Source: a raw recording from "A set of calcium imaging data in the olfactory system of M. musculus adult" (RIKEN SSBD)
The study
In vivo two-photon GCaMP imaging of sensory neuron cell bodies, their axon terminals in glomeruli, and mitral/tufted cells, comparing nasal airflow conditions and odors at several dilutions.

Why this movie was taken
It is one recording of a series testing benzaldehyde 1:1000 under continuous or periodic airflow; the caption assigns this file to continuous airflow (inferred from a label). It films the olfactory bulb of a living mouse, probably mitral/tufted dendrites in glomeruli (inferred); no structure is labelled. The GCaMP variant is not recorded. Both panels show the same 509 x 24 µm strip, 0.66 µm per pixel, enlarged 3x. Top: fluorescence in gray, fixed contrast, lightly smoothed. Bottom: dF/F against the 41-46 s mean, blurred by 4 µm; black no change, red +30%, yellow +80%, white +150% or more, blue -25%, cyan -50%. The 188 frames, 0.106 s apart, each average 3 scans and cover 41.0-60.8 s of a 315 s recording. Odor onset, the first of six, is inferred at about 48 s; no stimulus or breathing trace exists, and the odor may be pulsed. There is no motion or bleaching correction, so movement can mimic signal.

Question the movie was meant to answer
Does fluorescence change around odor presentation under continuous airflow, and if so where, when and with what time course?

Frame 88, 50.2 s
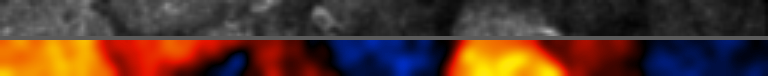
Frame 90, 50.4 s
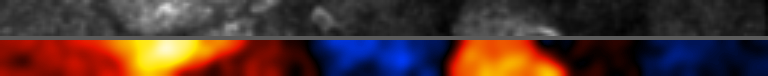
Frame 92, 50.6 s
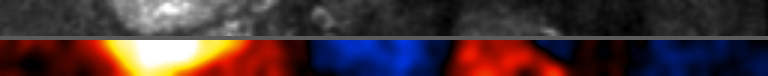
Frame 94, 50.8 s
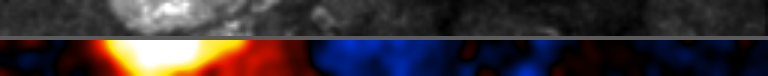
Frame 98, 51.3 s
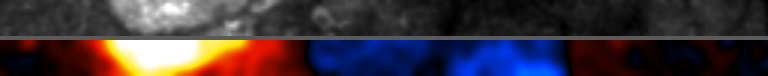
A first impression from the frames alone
One glomerulus changes from repeated bursts to a sustained plateau while its neighbours fall silent, then switches off abruptly. Seen: it shares two bursts about 0.6 s apart with other territories, then ignites again at 50.3-50.5 s while they relax. Its core stays at or above +150% (top of the scale) until about 52.2 s. The decline is first slow, to about +110% at 53.0 s, and then fast, to +50-60% at 53.4 s. Known: external tufted cells excite one another within a glomerulus and can amplify input. Inference: a plateau with slow sag and then rapid collapse resembles a self-sustained network state ending at a threshold. Continuing odor followed by offset would give a similar shape, and display saturation may hide cycles within the plateau.

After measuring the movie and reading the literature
One glomerulus resumes firing after its neighbours stop
After two brief odor bursts, one of five measured glomeruli in a mouse's olfactory bulb became strongly active again for a few seconds and then faded over about two seconds; it did so in both movies, and under pulsed air it rose and fell with the pulses, so continuing input is likelier than a self-sustained state, although the cause was not tested.

What could not be tested comes first. These files hold one odor presentation per airflow condition, with no valve or breathing record, no sensory-terminal imaging and no drugs. The cause of the late activity is therefore inferred.

What is seen: in a strip of mouse olfactory bulb, benzaldehyde drives glomeruli in two bursts about 0.6 s apart. In 1 of 5 territories measured, in 2 of 2 movies, activity dips and then returns strongly for several seconds. Under continuous airflow the bursts reach +483% and +511%, the dip +73% and the plateau about +330 to +369% until 52 s. The plateau covers the same territory as the bursts. Not all neighbours are silent: glomerulus E is still active at re-ignition, and A and F show weak late rises.

The decline does go from slow to fast: its slope changes from -0.42 to -1.68 dF/F per second at 52.0 s. My first draft denied this and was wrong. But the fall takes 2.0 s, four times longer than the indicator would need for a sudden stop, so 'switches off abruptly' is not supported.

The companion movie, with air pulsed every 0.6 s, speaks against a sealed, self-sustained state. The same glomerulus re-ignites, but is modulated at the pulse rate (0.36, against about 0.2 before odor), with a timing shifted by about 130 degrees that its neighbour D does not share. It fades over seven successive peaks. This favours ongoing sensory input. Against that reading, the modulation is only about a tenth of the fluorescence; most of the plateau is tonic and could come from lasting odor, recurrent amplification, or both. The plateau ends 1.6 s earlier under continuous flow, but one trial each cannot separate airflow from chance.

Release from inhibition by E is weakened as a trigger, because under pulsed flow the glomerulus re-ignites while E stays level.

Could processing have produced it? Each frame averages three scans and the image is smoothed, which can blunt fast edges by about 0.1 s but cannot make a two-second plateau in one territory. dF/F scaling alters amplitudes, not timing. The excerpt removes five presentations, so repeatability is unknown. Shared motion would not single out one glomerulus; some per-frame registrations in the periodic movie failed and were not checked individually.

The nearest paper opened, PMC8059884, already reports glomeruli with adapting, late and tonic input to one odor. PMC8578712 finds a modest role for multisynaptic excitation, while PMC6597857 leaves room for it. What is left is the burst-dip-plateau order in one glomerulus under two airflow modes: a new example of a known kind.

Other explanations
1) Recurrent tufted-cell excitation amplifying or prolonging a waning input: about 20%, raised because of the large tonic component. Needs terminal imaging or drugs; not excluded. 
2) Fully self-sustained state collapsing at a threshold (first reader): about 8%. For: flat top, bend at 52.0 s under continuous flow. Against: fall takes 2.0 s; pulse-by-pulse fade and preserved airflow modulation in the periodic movie. 
3) Release from inhibition as glomerulus E stops: about 10%. For: in continuous flow B ignites as E goes from +134% to +20% (50.43-50.75 s). Against: in periodic flow B goes 1.13 to 3.98 over 50.33-50.65 s while E stays at 1.66-1.80. 
4) Odor-offset response or afterimage: about 10%. Most glomeruli stop around 50.0-50.3 s; no valve time to test it. E continuing past then is weak evidence against. 
5) Motion, focus, bleaching or processing: about 2%. 
6) Different sister cells for bursts and plateau: overlapping dendrites cannot be separated; a gross spatial split is unlikely.

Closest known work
Nearest opened: PMC8059884 (2021, passages read). Glutamate input to mitral/tufted dendrites adapts in some glomeruli while others, at higher concentration, recruit responses over repeated inhalations, often with a rising tonic component; some responses are uncoupled from respiration; calcium and glutamate patterns are highly correlated. Same: early-adapting and late or tonic glomeruli for one odor, already in the input. Left as new here: the burst-dip-plateau order in one glomerulus, compared under continuous and pulsed airflow (in the passages read). 
PMC8578712 (passages read): blocking multisynaptic excitation changes glutamate drive and slow dynamics only modestly, which speaks against recurrent excitation as the main source; same-glomerulus test here is missing. 
PMC6597857 (passages read): mitral/tufted responses can be multiphasic and outlast sensory input, possibly through intrinsic properties or external tufted cells; this supports rival 1. 
PMC3027679 (rat, passages read): continuous clean airflow induces no slow rhythm. Same: fits the unmodulated plateau. Differs: does not explain two 0.6 s bursts. 
PMC4672005 (passages read): temporal profiles change with concentration and adaptation. 
PMC3761593 (odor afterimage): could not be opened. PMC8474650: abstract only.

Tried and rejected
My own first-draft claims corrected: 'no knee' and 'the colour scale explains the slow-then-fast decline' are withdrawn, because slope fits find an acceleration at 52.0 s. The 1 px scale is 0.66 um (768 px for 509 um), not 0.2 um. 
Hidden cycle in the continuous plateau: not found; the same fit detects it in the periodic movie. 
Motion: three-frame-averaged shift on structured parts at most 1.1 px, mean 0.34 px or less. A per-frame rerun gave at most 0.4 px in the main movie; in the periodic movie it gave values up to 117 px, which I read as registration failures, not motion, but did not check frame by frame; sniff-rate shift amplitude there was about 0.16 px both before odor (x) and in the plateau. 
Clipping: up to 6.6% of E's pixels are at black during its trough, so E's negative values are slightly limited; B is not affected. 
First motion run failed on a software argument. Search limit reached.

